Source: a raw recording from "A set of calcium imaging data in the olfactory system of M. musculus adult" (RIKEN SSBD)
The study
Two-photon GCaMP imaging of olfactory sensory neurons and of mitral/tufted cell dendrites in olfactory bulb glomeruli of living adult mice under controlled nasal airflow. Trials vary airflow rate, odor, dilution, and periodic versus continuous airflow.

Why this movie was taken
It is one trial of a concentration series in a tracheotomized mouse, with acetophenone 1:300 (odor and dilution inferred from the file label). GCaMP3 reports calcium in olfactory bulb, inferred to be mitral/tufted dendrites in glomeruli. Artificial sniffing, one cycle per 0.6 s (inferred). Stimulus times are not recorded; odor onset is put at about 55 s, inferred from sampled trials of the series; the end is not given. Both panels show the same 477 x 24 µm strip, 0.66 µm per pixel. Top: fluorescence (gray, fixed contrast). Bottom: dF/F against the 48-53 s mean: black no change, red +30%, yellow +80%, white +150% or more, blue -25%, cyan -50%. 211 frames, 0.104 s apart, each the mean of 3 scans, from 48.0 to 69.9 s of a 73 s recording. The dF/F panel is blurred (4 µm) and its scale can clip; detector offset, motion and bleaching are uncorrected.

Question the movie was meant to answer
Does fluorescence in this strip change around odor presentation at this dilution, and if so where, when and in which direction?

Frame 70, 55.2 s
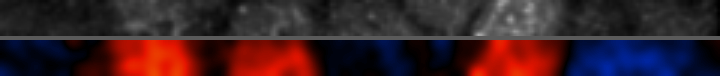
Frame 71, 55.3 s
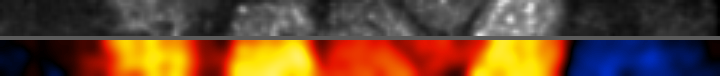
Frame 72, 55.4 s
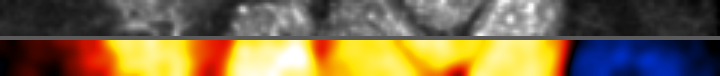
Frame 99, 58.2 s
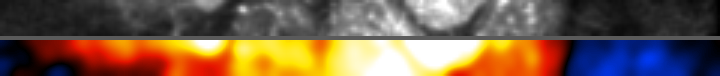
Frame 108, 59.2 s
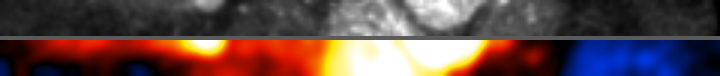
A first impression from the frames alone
The glomeruli that fire first fade during the odor, while the pair that fires 0.1 s later is re-excited by every sniff. Seen: three patches rise at 55.2 s and the late pair at 55.3 s. The early three decay to about 0-30% above rest by 59-60 s, while the late pair keeps sniff-locked peaks until 61.4-61.5 s. In the brightest neuropil the peaks shrink sniff by sniff (about 138, 130, 115, 84, 49%). Odor therefore still reaches the nose during the fade, so persistence belongs to each glomerulus and here runs opposite to onset order. Inference: the most sensitive receptors respond first and then meet receptor adaptation, depolarization block, presynaptic inhibition or local inhibition. The slower fade in the 1:8100 trial fits an effect of drive strength for two of the three early glomeruli, but not for the first patch.

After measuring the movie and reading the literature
First-responding glomeruli fade; later ones follow every sniff
In one trial with a strong odor in one mouse, three patches of bulb tissue that lit up first lost most of their signal within about four seconds, while two patches that lit up slightly later kept pulsing with each sniff until the odor ended; at a weaker odor only one of the early three faded as fast.

What could not be tested comes first: there is no imaging of sensory input, no drug, no repeat at 1:300 and no source text. The cause is therefore untested.

At acetophenone 1:300, three of three early patches of presumed mitral/tufted dendrites lost their signal while the odor continued. Half was gone 2.6-2.9 s after onset and 7-11% of peak remained at 4.3 s. Two of two late patches, and a small round structure, kept 85-96% and fell by half only after the odor ended. The late pair still peaked with sniffs at 61.3-61.5 s. A region at the right stayed suppressed from 54.99 to 61.14 s, so the odor was still arriving. Motion, bleaching and clipping do not explain a loss confined to some neighbours.

Onset is less clean than stated. Early and late patches differ by one frame, but each frame averages three scans, and latency drifts by up to 42 ms with row inside one patch. With rows matched, the gap is about 14-25 ms at 10-30% of the first-sniff maximum and absent or reversed at half-rise; at fixed dF/F it is 54-73 ms. The early group starts first, but the second patch is only just ahead of the late pair.

At 1:8100 only one of three early patches fades as fast (2.65 s). The second is slower (4.70 s) and the neuropil brightest at rest, among the earliest, falls by half only after the odor. In that trial first-sniff amplitude tracks persistence as well as latency does. Being early is thus not sufficient, and a general rule is not shown.

The likeliest cause is adaptation of strongly driven receptor input, by inference. Glutamate imaging on the same dendrites found that higher concentration turns sniff-locked input into adapting input in many glomeruli, reduces sniff locking, and in one example adapts the most sensitive glomerulus while others build up (PMC8059884); input and output dynamics correlate closely there. Slower habituation is also peripheral in one study (PMC4585128). Against this, the first patch fades alike at both dilutions, and another study found output declining with stable input over repeated pulses (PMC8474650). Depolarization block is less likely, because calcium returns near rest.

The fade is real and of a known kind. Left as new is only a possible link between first-sniff latency and persistence, seen in six regions of one mouse with one odor and one trial per dilution. I found no plot of it, but the source paper was unavailable. The remaining dilutions and the guaiacol series suggested by the file name would test it.

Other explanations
1. Bulb-level adaptation or inhibition of M/T output (presynaptic feedback counted here, periglomerular or lateral) with stable receptor firing, about 25%. For: repeated odor reduced M/T output while receptor input stayed relatively stable (PMC8474650). Against: that protocol is repeated pulses; nothing here separates input from output.
2. Depolarization block of M/T cells, about 5%. For: weak sniff modulation in A at peak. Against: block would be expected to leave dendritic calcium raised at first, whereas it falls near rest; E keeps sniff peaks while declining (inference).
3. Odor depletion or airflow failure, under 3%. Against: C, D, spot and right-hand suppression last to the end.
4. Motion, bleaching, clipping, under 3% for the fade. Against: checks.
5. Onset order and persistence are unrelated and line up in this strip by chance, about 40% (a rival to the rule, not exclusive with 1-2). For: six ROIs, C and D have near-identical traces and may not be independent, E at 1:8100 breaks the pattern, onset gaps are near zero at half-rise.

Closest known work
PMC8059884 (opened): nearest. Same: mouse M/T dendrites, artificial inhalation at 2 Hz, many glomeruli per field; many change from inhalation-locked to highly adapting as concentration rises while others barely adapt; inhalation coherence falls (0.86, 0.75, 0.56). Fig. 5E caption: the most sensitive glomerulus shows increased adaptation at the higher concentration, others facilitate. Different: glutamate sensor for the concentration series, other odors; no plot of onset latency against persistence in the passages read. That plot is what is left as new.
PMC6666444 (Lecoq 2009, peripheral adaptation at high concentration): tried, not open; known here only as cited in PMC4585128.
PMC4585128 (opened): habituation after 30 s odor in GCaMP2 mice, nerve-stimulation response spared, hence peripheral; onset order not compared in the passages read.
PMC8474650 (opened): heterogeneous M/T adaptation with stable input over repeated pulses; supports the bulb rival.
PMC12236928 (opened): earliest glomeruli are the most sensitive and stable across concentration; passages read do not address multi-sniff fade.
PMC5890244 (opened): sensitivity sets latency order in its model; first sniff only, to avoid adaptation.
PMC11908152 (opened): concentration-response diversity, acetophenone included; says its non-monotonic decrease is not rapid adaptation.
PMC3610170 (opened): response decay over sniffs, modelled as a function of sniff number. PMC7198493 (opened): receptor neuron silencing, mechanism lead only.

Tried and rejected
WITHDRAWN from my first version: that onset order 'repeats exactly' and that the gap holds at 50%; matched rows remove or reverse the gap at 50%.
ACQUISITION. Frames are means of 3 scans at 0.104 s, so 20-50 ms latencies are interpolated below frame time; in-patch row skew reaches 42 ms. Averaging or raster skew could therefore create or erase the smallest gaps, but not a fade lasting seconds. Smoothing can leak light: residual A signal rises from 0.08 to 0.22 near the spot (rows 0-8). One 24 um strip and an excerpt of one trial: regions outside, and deeper planes, are unseen.
ARTEFACTS OF THE FADE. Gray saturation 0-2% of ROI pixels, D 13%, which could hide only changes in D. B and C+D shift 0.5 px or less; the E crop registers -2 px at 59-61 s at 1:300 while C+D in the same frames shift 0.2 px or less, probably altered contrast, but a local shift is not fully excluded. Offset cancels in normalised fractions. No identical consecutive frames. Bleaching contradicted by C and D.
Post-odor levels of A, C and E fall 12-20% below baseline at 1:300: slight bleaching or undershoot, too small to explain the fade.
Pixelwise Spearman 0.84 and 0.44: pixels not independent, p values unused. First-sniff amplitude against persistence, six ROIs: -0.14 at 1:300 but -0.89 at 1:8100, so at 1:8100 amplitude predicts as well as latency.
Not followed: PMC6666444 and PMC2657066 not open; one guessed id was a wrong paper.

